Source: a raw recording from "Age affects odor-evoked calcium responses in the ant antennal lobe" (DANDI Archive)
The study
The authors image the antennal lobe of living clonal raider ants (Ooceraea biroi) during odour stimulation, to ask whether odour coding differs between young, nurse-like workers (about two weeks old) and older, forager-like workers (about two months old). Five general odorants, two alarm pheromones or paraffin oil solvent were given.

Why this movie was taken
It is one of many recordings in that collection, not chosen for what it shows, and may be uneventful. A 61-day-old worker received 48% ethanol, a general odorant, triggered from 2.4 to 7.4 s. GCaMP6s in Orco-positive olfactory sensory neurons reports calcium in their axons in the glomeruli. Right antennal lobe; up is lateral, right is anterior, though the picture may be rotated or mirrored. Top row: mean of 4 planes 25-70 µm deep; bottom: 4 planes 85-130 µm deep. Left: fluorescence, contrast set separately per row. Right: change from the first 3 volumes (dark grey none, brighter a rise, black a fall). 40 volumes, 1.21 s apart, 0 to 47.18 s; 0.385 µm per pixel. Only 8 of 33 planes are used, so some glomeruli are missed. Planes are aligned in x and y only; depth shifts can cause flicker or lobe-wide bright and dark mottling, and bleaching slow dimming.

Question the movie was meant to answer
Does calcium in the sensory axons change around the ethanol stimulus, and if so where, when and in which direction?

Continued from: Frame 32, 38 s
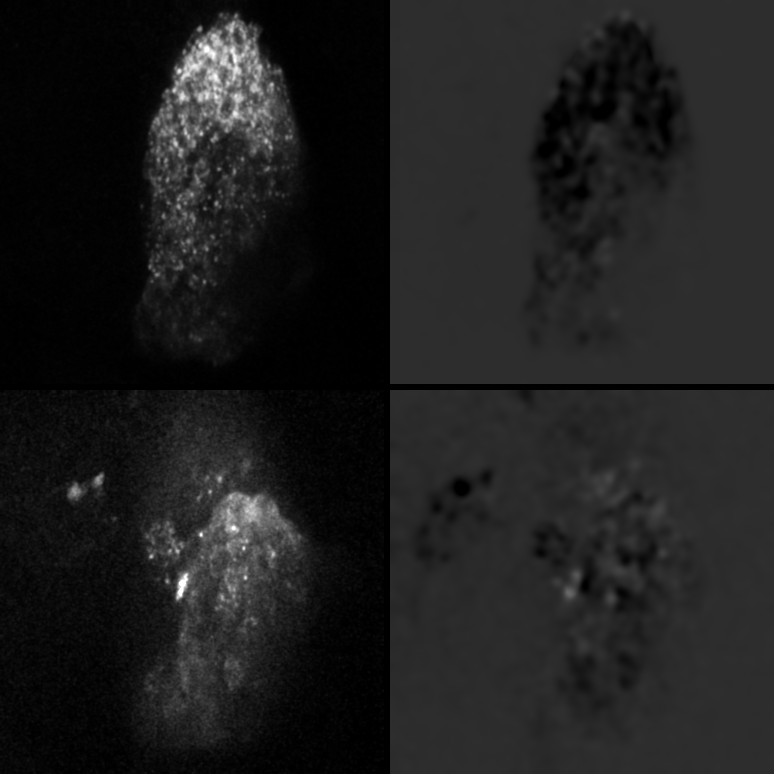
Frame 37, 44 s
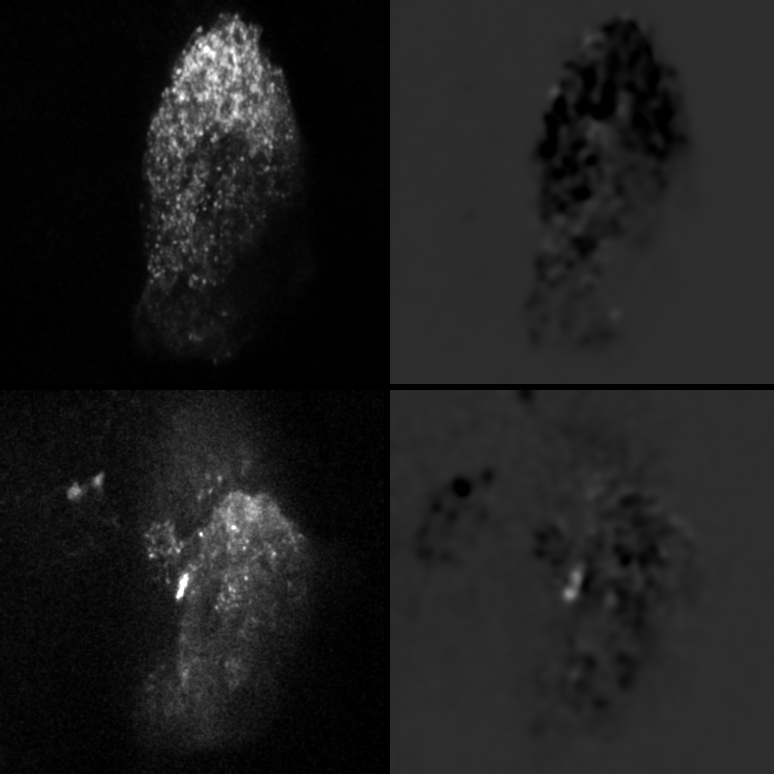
The sensory axons still show no new calcium response about 36 s after the ethanol trigger ended, but a brief realignment helps separate movement from lasting dimming. The deep tissue stays displaced through 41 s. At 42 s the lateral terminals fade, and the shallow losses blend from coarse mottling into smooth dimming; by 44 s the coarse mottling has partly returned, with only a trace of the lateral terminals. The two depths therefore probably shift together at 42 s, unlike at 25 s.

The smooth shallow loss at 42 s, close to a fifth of the starting signal, spreads across the terminal mass as bleaching or lower resting calcium would, while the sparse posterior axons stay dim throughout. The ring's separate dark spots merge into one faint, even loss, but its average signal does not recover, so a change of slice redraws its terminals without explaining all of its dimming.

The cluster beside the ring brightens along most of its length at 42 s and stays bright at 44 s, about a quarter above its starting level. Spontaneous calcium entry is possible, but its abrupt gain coincides with the shift and is far too late to tie to ethanol.

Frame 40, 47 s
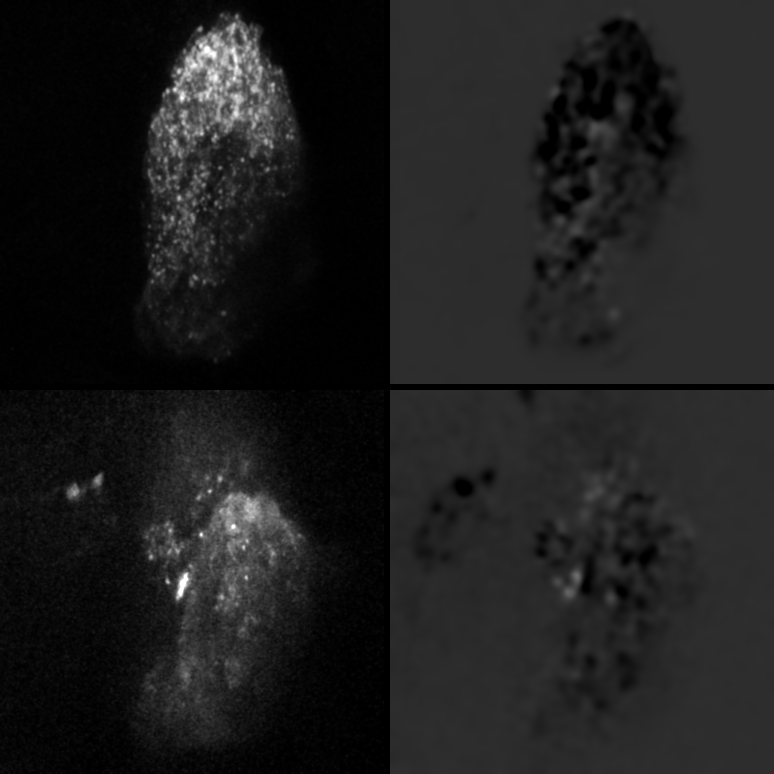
The sensory axons finish the recording, about 40 s after the ethanol trigger ended, with no late calcium rise. The deep tissue stays fairly close to its baseline position through 46 s, then shifts once more at 47 s: lateral terminals brighten, the ring and adjacent mass break into sharper losses, and the shallow dimming becomes grainier in the same volume, so both depths probably move together again.

The cluster beside the ring argues against the spontaneous calcium entry considered at 44 s. Its gain weakens and narrows by 46 s, then at 47 s lies on its posterior side with a dark strip along its anterior side, as sideways displacement predicts.

The shallow terminals and sparse posterior axons remain dim in both positions, most likely from bleaching, although lower resting calcium is not excluded; the lateral glomerulus that brightened from 5 to 12 s has dimmed at least as much as its neighbours, so its gain did not last. Overall, this worker probably gives one weak, local activation by ethanol in the sampled planes, and no convincing suppression; a response in unsampled glomeruli could have been missed.

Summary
Olfactory sensory neurons carry odour signals from the antenna to glomeruli in the antennal lobe. Odorants open receptor-Orco channels; the resulting spikes let calcium into the terminals, which GCaMP6s reports. In this worker the terminals formed a dense mesh around many small glomeruli, with a small ring and sparse posterior axons in the deeper planes.

Ethanol was triggered from 2.4 to 7.4 s. Terminals in one compact patch in the middle of the shallow lateral mass brightened from 5 s, peaked about 15% above baseline at 8 s and had largely faded by 12 to 13 s. From 8 to 11 s the deep tissue probably also shifted in depth: lateral puncta and medial outlines appeared while the neighbouring mass lost signal. Similar changes returned at 17-21, 23, 27 and 30 s, more slowly around 35-41 s, and at 47 s, with realignment between them, notably at 22 and 42 s. Repeated movement explains these paired changes better than calcium. The sparse posterior axons faded steadily from 4 to 5 s, by about a third at the end; the shallow terminals lost almost a fifth, most likely from bleaching.

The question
This movie answers the question partly: calcium probably rises, weakly, in one lateral glomerulus or small group of glomeruli in the shallow planes. The patch, about 16 by 10 µm, was unchanged at 4 s, up 9% at 6 s while its surroundings and the tissue position had barely changed, and decayed after the trigger. In another ethanol recording from this ant the matching patch rose about 30%; with ethylpyrazine it did not rise. No solvent trial was compared, and movement from 7 s makes the size and decay uncertain. A deep axon cluster beside the ring brightened by 15-19% at 4-5 s and then faded, but its later gains sat beside losses and it did not rise in this ant's other ethanol recording, so it is not a secure ethanol response. No fall can be assigned to ethanol: late dimming is too slow and lasting. A response in unsampled glomeruli remains possible.

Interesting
1. The deep tissue repeatedly returned to a similar displaced state. Muscle contraction or haemolymph pumping could drive this; the first large shift, near the end of the ethanol pulse, might even be behavioural, but one trial cannot show that. I am fairly confident of movement, not of its cause. Filming the body, with a calcium-insensitive fluorophore in the same axons and solvent trials, would test it.

2. The ring at 0 s and the medial outlines at 8 s have dim centres, suggesting that Orco-positive axons end mainly in glomerular rims. In hornets, olfactory axons form claw-like endings that penetrate the glomerulus's outer rim (PMC5469875). Confidence is moderate, because planes were averaged. Co-staining GCaMP, synapses and projection neurons would map these zones.

3. The deep cluster beside the ring may belong to odour-sensitive neurons tuned to something else: in an ethylpyrazine recording from this ant the same structure brightened by about 45% and stayed up for many seconds. Its small early rise here could then be spontaneous firing, weak activation or movement; confidence in any of these is low. Repeated trials of both odours and solvent, with a calcium-insensitive reference, would separate them.

